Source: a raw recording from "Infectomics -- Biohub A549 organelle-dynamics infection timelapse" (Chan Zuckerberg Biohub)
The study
Live human A549 lung adenocarcinoma cells carrying fluorescent reporters were imaged in 3D over time on Mantis, a correlative label-free and light-sheet microscope. Conditions were uninfected (well B2), dengue virus at MOI 5 (B3) and Zika virus at MOI 5 (B4), with 81 fields each.

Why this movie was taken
It is one Zika-well field from a collection made to follow organelle dynamics during infection; nobody chose it for what it shows. Left: fluorescence, green = CAAX-mScarlet (plasma membrane), magenta = H2B-IFP (nucleus). Right: label-free phase of the same field, one plane. No channel reports which cells are infected. There are 11 frames, 120 min apart, from 5 to 25 h after infection (taking the archive's 'hours post perturbation' as the first frame); 0.260 µm per pixel. Virus was added before filming began. Fluorescence is a projection that may not span the cells' whole depth, shown at gamma 0.7 with fixed contrast; the brightest parts can saturate. Bleaching, drift and focus are uncorrected. Fields of one well can overlap, so they are not independent replicates.

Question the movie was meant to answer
What, if anything, changes in the shape, membrane, nuclei, number and label-free appearance of cells in a Zika-exposed well between 5 and 25 h?

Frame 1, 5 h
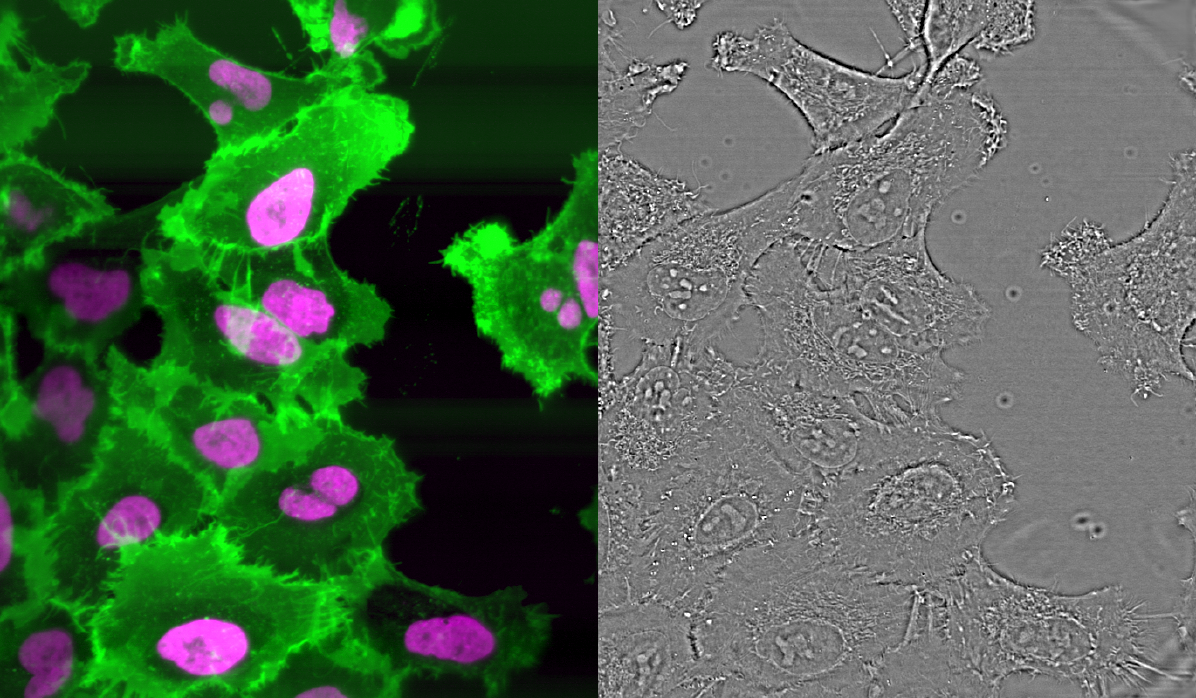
These are A549 lung epithelial cancer cells, which spread as flat sheets, crawl and divide. CAAX-mScarlet, anchored by its lipid tail, mainly outlines the plasma membrane, while H2B-IFP reports chromatin. Phase shows refractive detail without labels: nucleoli inside nuclei and granular or thread-like organelles around them. In other work, Zika virus enters by endocytosis and copies its RNA on remodelled ER near the nucleus, and infected cells can later vacuolate, round up and die. The movie asks whether such changes emerge by 25 h. At MOI 5 most cells could have received virus, but nothing here identifies the infected ones.

At 5 h the cells look attached and healthy. They form a loose sheet bordering open substrate, with fine protrusions at contacts and bright, probably ruffled or folded membrane at some free ends. Dotted membrane traces on the bare substrate are probably left by cells that crawled past. Nuclei are mostly smooth ovals with clear nucleoli, though some are lobed, and two cells carry small extra chromatin bodies, probably from earlier faulty divisions, common in cancer lines. I see no rounded mitotic cells, widespread blebbing or large vacuoles. This fits either early infection or no infection, so it serves as a baseline.

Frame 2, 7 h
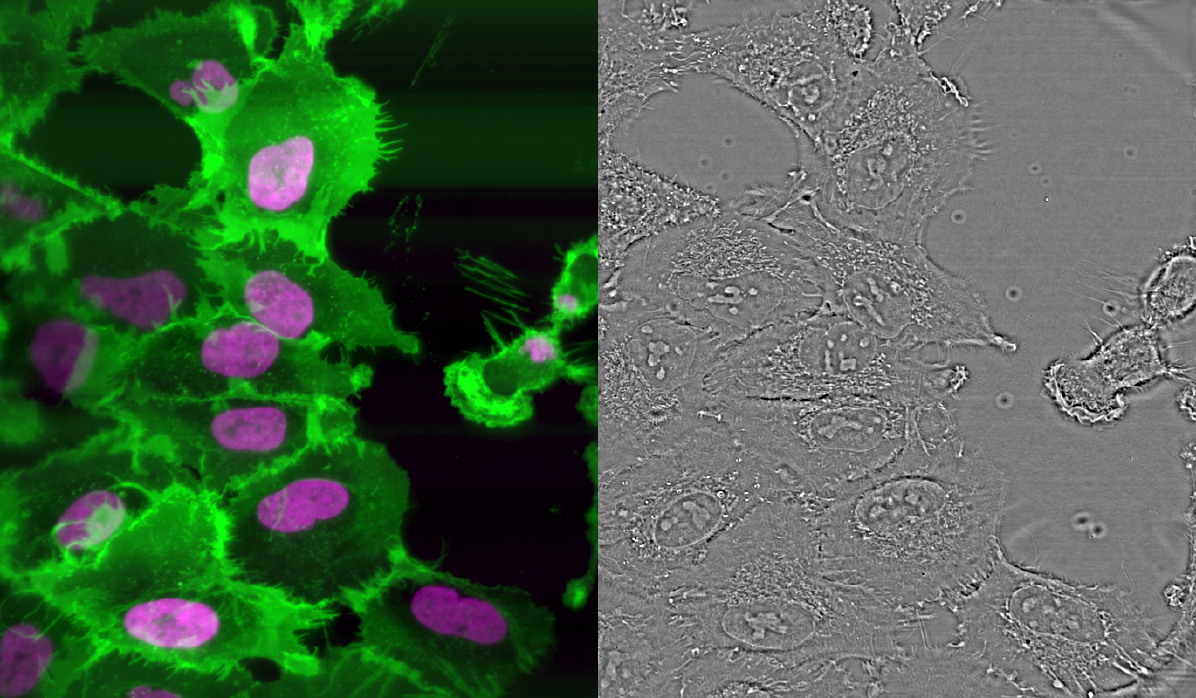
The sheet is crawling and remodelling, and one cell at its isolated right side has changed most. The broad cell with extra chromatin bodies has pulled in from its former footprint, leaving straight CAAX-positive threads that are probably retraction fibres still stuck to the substrate. Two narrow, strongly refractive parts, each with a small chromatin mass, now lie at the field edge, and one ends in a ruffled, crescent-shaped margin. They could be daughters respreading after an unseen division, or a contracted cell with abnormal nuclei; two hours between frames and the cut-off view leave this open. The ruffling argues against simple death.

Within the sheet, the top cell has lost its bright leading lobe and become compact, with fibres along its free edge. The adjacent lumpy nuclei below it are now smoother ovals with a clear membrane boundary between them, perhaps sister nuclei maturing after division. Other cells stay spread with distinct nucleoli, so there is no field-wide cytopathic change, and none of this identifies infection.

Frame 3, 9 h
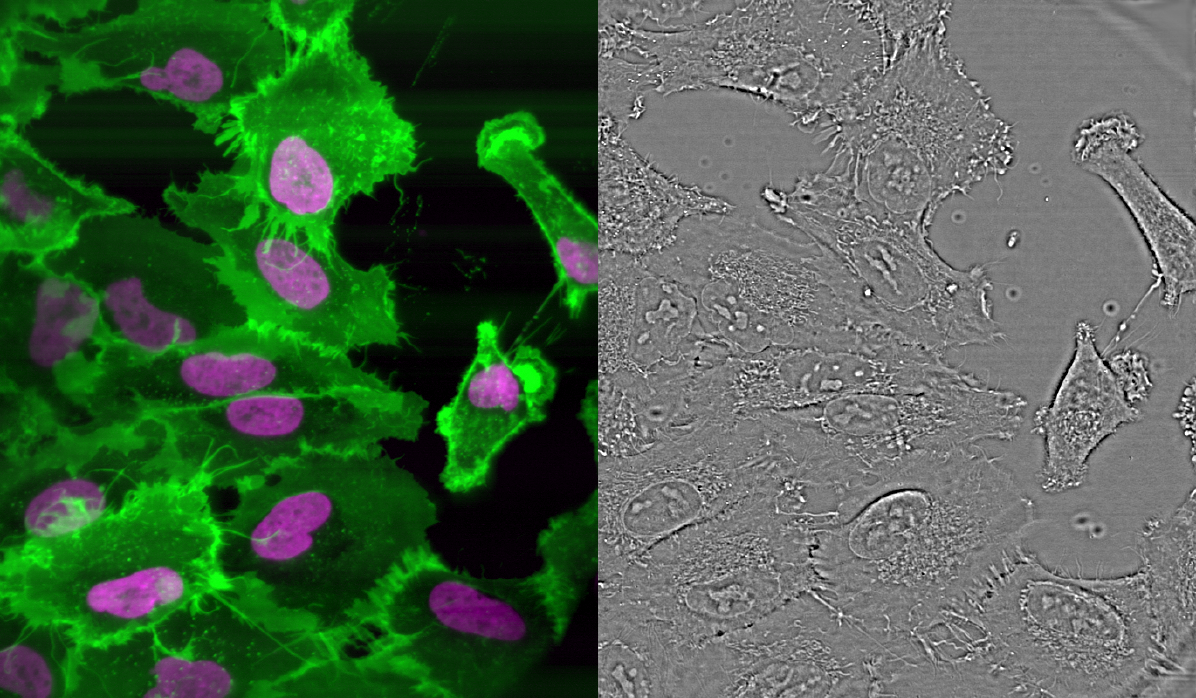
The two isolated cells are almost certainly daughters of a recent division, because a chromatin bridge still ties them: a faint H2B-IFP thread runs straight from one nucleus to the other, inside one of the membrane strands that join the cells. The neighbouring strands carry CAAX-mScarlet but no comparable H2B thread, so they are probably retraction fibres. The small, compact chromatin masses have become larger nuclei, as expected when chromatin decondenses in early G1, although the mitosis itself was not seen. A bridge means that some DNA failed to separate, which fits the parent's extra chromatin bodies. One daughter is elongated behind a broad ruffled front, probably driven by actin; the other has several competing ruffles and a lobed nucleus.

The straight fibres seen at 7 h have largely broken into dots, supporting the idea that dotted traces mark former cell footprints. In the sheet, the supposed sister nuclei have separated as their cells slide past neighbours, and the middle cells push broad lamellae into open substrate. Nucleoli remain distinct, with no widespread rounding or vacuolation. Active crawling continues, without a recognisable Zika effect.

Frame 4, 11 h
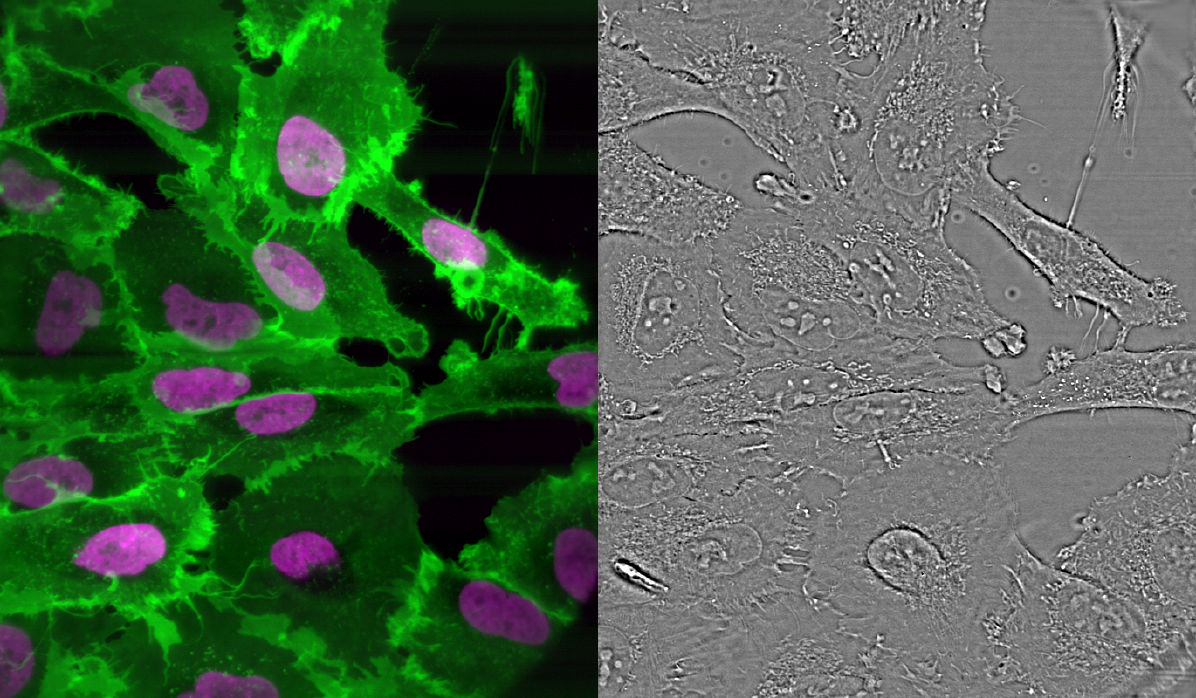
One presumed daughter has crawled back to the sheet and now touches it, still tied to its sister by the chromatin bridge. The long membrane thread leaving its nucleus carries H2B-IFP along much of its length, so it is more than a detaching tail. It leads away from the sheet, to fibres near a former ruffled front and a refractive strip at the field edge, where the sister probably lies just out of view. Which daughter is which cannot be told across the two-hour gap. The slender cell with a lobed nucleus that reaches the sheet through a narrow process is probably a newcomer: its nucleus is only about half as bright in H2B-IFP, its CAAX-mScarlet is weaker, and the bridge does not lead to it. Ring-shaped membrane folds beside the daughter's nucleus and at a neighbouring sheet cell's tip may be circular ruffles or macropinocytic cups.

In the broad cell below, the elongated, notched nucleus has become compact and rounder, with a strong phase outline. Its H2B and CAAX signals fade on one side, so it may be tilting or partly leaving the projected depth; condensation is not established. Other cells remain spread with distinct nucleoli, so this single change does not identify infection.

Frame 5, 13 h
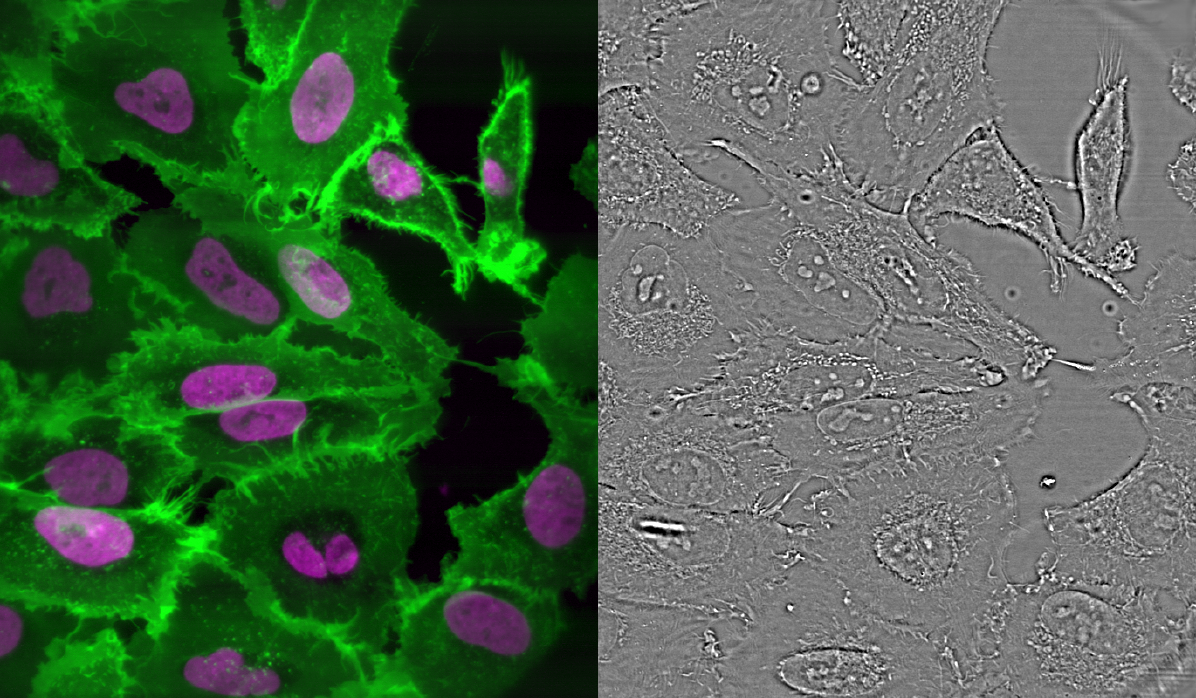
The broad lower cell's nucleus, compact at 11 h, is deeply cleft into two lobes inside a rim of granular organelles. This is partly a return to an old shape, since the same nucleus was already two-lobed at 5 h and only shallowly notched at 7–9 h. A zone of weak CAAX-mScarlet surrounds it and its projected H2B-IFP is still about half that at 9 h, so part of the nucleus probably lies outside the projected depth, exaggerating the change. The cell stays flat and nucleoli remain visible, arguing against mitosis or collapse so far. Organelles or cytoskeleton may be indenting the nucleus; in other work, Zika draws cytoskeleton and ER around the nucleus (PMC10766649), but irregular nuclei also occur in uninfected cancer cells. A lobed nucleus in the cell beneath it has gained a sharp phase outline, perhaps from a change in height.

In the gap, the daughter that reached the sheet has probably shortened into a triangle. A slender cell with a small visible nucleus and vigorous ruffles now stands where the chromatin thread led at 11 h, joined to the triangle by a membrane strand, so it is probably the sister returning to view. The sheet's ringed tip has become a broad lamella, so crawling continues without widespread rounding.

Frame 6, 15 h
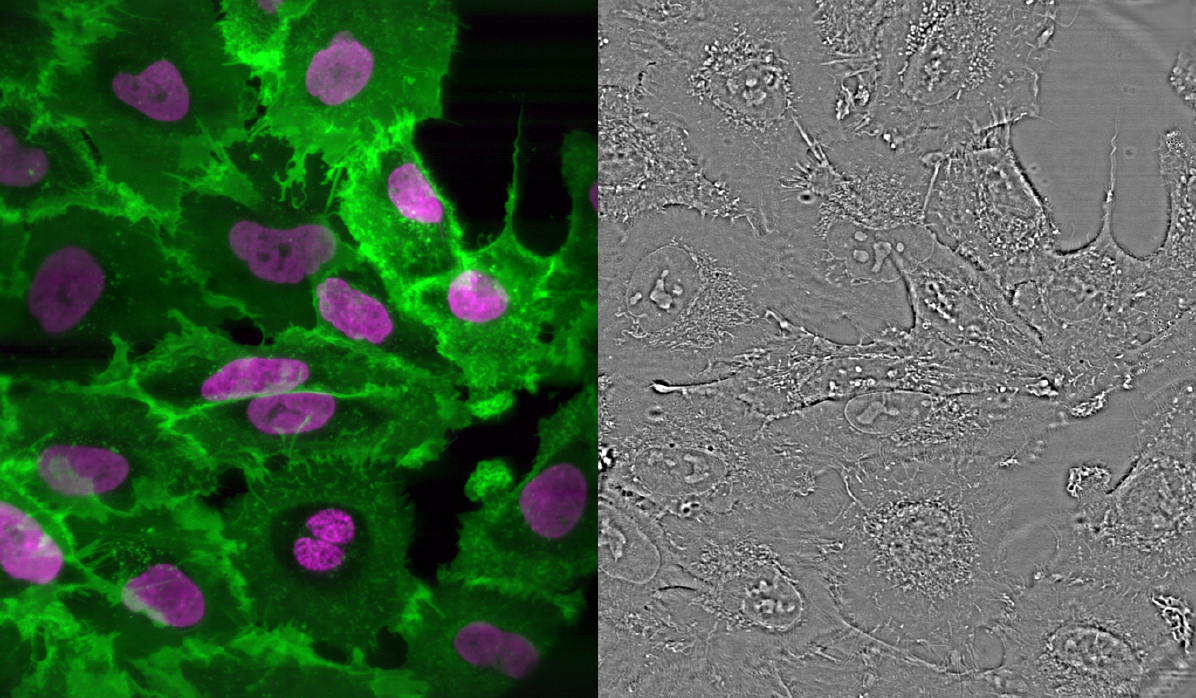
The broad lower cell is probably entering mitosis. Its cleft nucleus shows two rounded, touching lobes with coarse, mottled H2B-IFP, and in phase the nuclear outline and nucleoli seen at 13 h can no longer be made out among the surrounding granules. Condensing chromatin and fading nucleoli fit prophase, when a cell can still be flat, although a change in lobe thickness or focus could contribute. The zone of weak CAAX-mScarlet around the nucleus has widened, perhaps as the cell thickens there.

The two presumed daughters have spread and settled against the sheet, largely bridging the gap where they crawled. The slender one moved in the direction of its ruffled end, confirming that end as its front; its body is now broad, its nucleus rounder and larger in outline, and a long tail marks where it came from. The other has flattened from a triangle into a wider cell, and a faint H2B-IFP wisp leaves its nucleus toward its sister, so the bridge probably persists. Their restored adhesion argues against decline.

A mid-sheet nucleus, a smoother oval at 13 h, is saddle-shaped again, as it was at 9–11 h, and its neighbour is bumpier. Crowding could deform them, as could infection-related cytoskeletal change; the movie cannot distinguish these. I see no widespread rounding or vacuolation.

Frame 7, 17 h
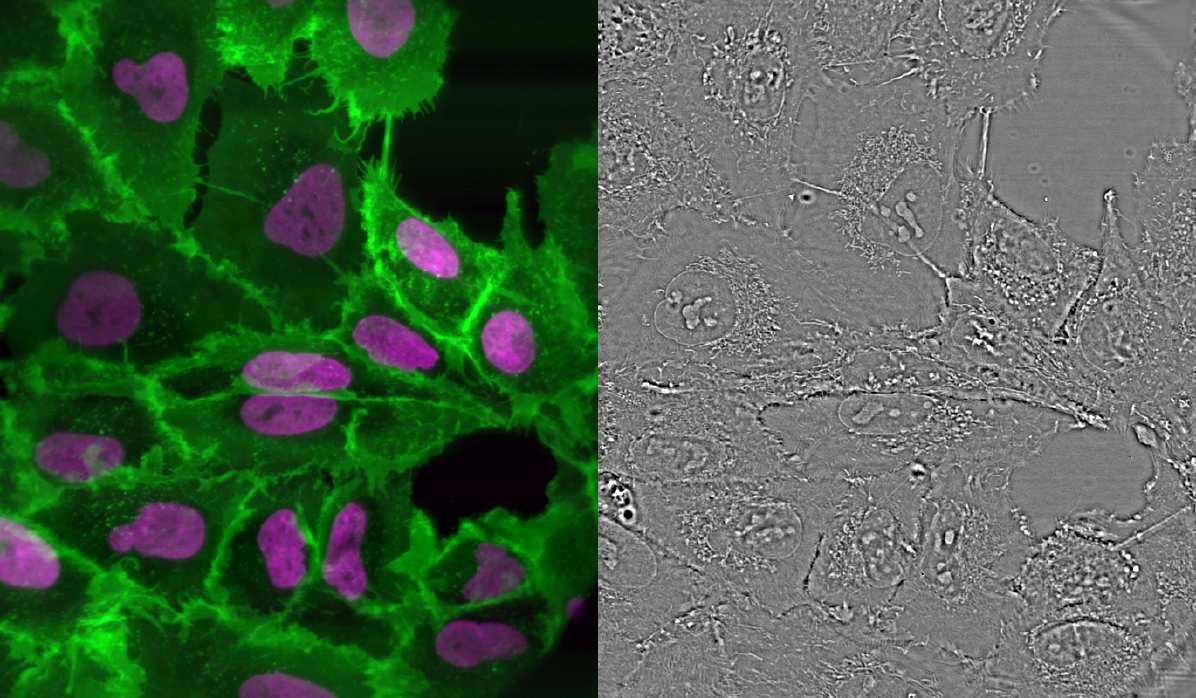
The broad lower cell has probably divided. Where it held one cleft, mottled nucleus at 15 h, two elongated nuclei of just over 200 µm² each now lie side by side with a CAAX-positive boundary between them, as expected after chromosome segregation and cytokinesis. Metaphase and furrowing fell between frames. Nucleoli and close spacing suggest early G1 daughters, and division argues against viral arrest of that cell, whether infected or not.

The saddle-shaped nucleus has moved and become a smoother triangle, so its deformation was reversible, favouring transient mechanical stress over lasting damage. Its flat cell, and another to the left, hold a dense cap of phase granules with CAAX dots on one side of the nucleus, probably organelles gathered around the centrosome. The two presumed daughters now share a bright, straight contact that the faint chromatin thread crosses, and the slender one's tail has shortened to a stub.

The cell bordering the remaining hole has shifted inward, its nucleus angular amid dense granules and reduced from about 250 to 150 µm² with roughly half the H2B-IFP. That could be contraction, or one daughter of another unseen division. A bubbly, refractive cluster at the field edge is new, but could be debris. No widespread cytopathic change appears.

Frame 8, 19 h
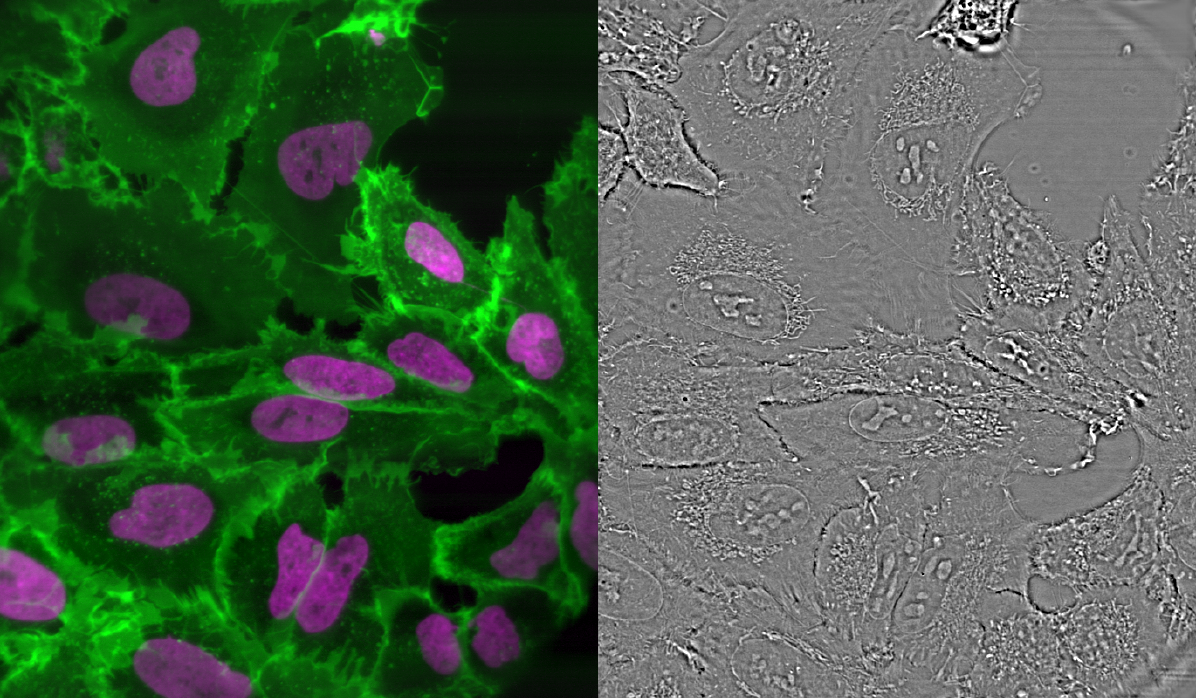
Two more cells have probably divided. Below the remaining hole, two smaller, separate nuclei of about 140 µm² now lie where one lobed nucleus lay at 17 h, each with granular cytoplasm; mitosis itself was missed, and a clear membrane boundary is hard to see, so a binucleate cell remains possible. At the upper left edge, a flat cell has been replaced by two compact, strongly refractive bodies with a sharp cleft between them and small chromatin masses on either side, as expected soon after cytokinesis. The daughters inferred at 17 h stay paired, with broader nuclei pressed along their shared CAAX boundary.

The top cell has withdrawn from its spread footprint into a compact, strongly refractive mass with a small chromatin signal. It could be rounding for mitosis, dying or leaving the field; its cut-off body prevents a choice. Its flat neighbour has moved into this space, its nucleus shifting upward. The nuclear notch lies opposite the cell's granule cap, beside the triangular daughter's bright edge, so a neighbour's push is a likelier cause than the organelles.

The H2B-IFP thread between the triangular cell's nucleus and its sister is clear, so the chromatin bridge has lasted into interphase. Lamellae are shrinking the hole. Neither these divisions nor one retracting cell identifies infection.

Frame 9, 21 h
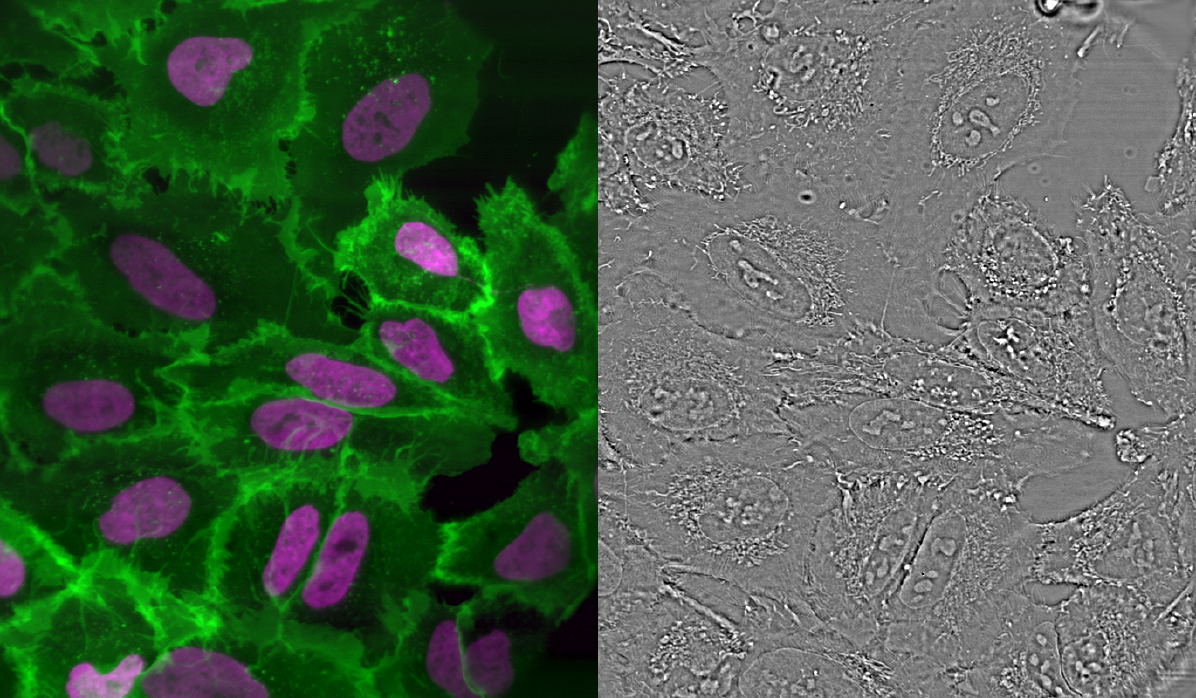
The cells divided earlier are settling into the sheet. Below the hole, a curved CAAX-mScarlet boundary now runs between the paired nuclei, making two daughters more likely than the binucleate cell I left open at 19 h. At the upper left edge, the two compact bodies have flattened into cells with a CAAX-positive border between nuclei that again show nucleoli, supporting division there. The daughters inferred at 17 h have straighter, rod-shaped nuclei set back from a taut shared border, which also shows sharply in phase; contact tension and elongation are probable causes.

The flat upper cell's notched nucleus is again a smooth oval, favouring transient mechanical strain, while granules and CAAX dots stay gathered on one side of it. The compact top cell has lost its chromatin signal from view, leaving a refractive body at the edge, so departure or detachment remains unresolved. Finger-like membrane folds now cross one mid-sheet nucleus, probably a neighbour's protrusions overlapping it. The triangular cell has drawn into a more compact outline with a spiky margin, yet stays granular and attached, and its chromatin bridge still runs to its sister, now slack and curved. The hole has opened upward as a contact parted, so closure is not steady. Most cells retain nucleoli and spread granular cytoplasm, without widespread cytopathic change.

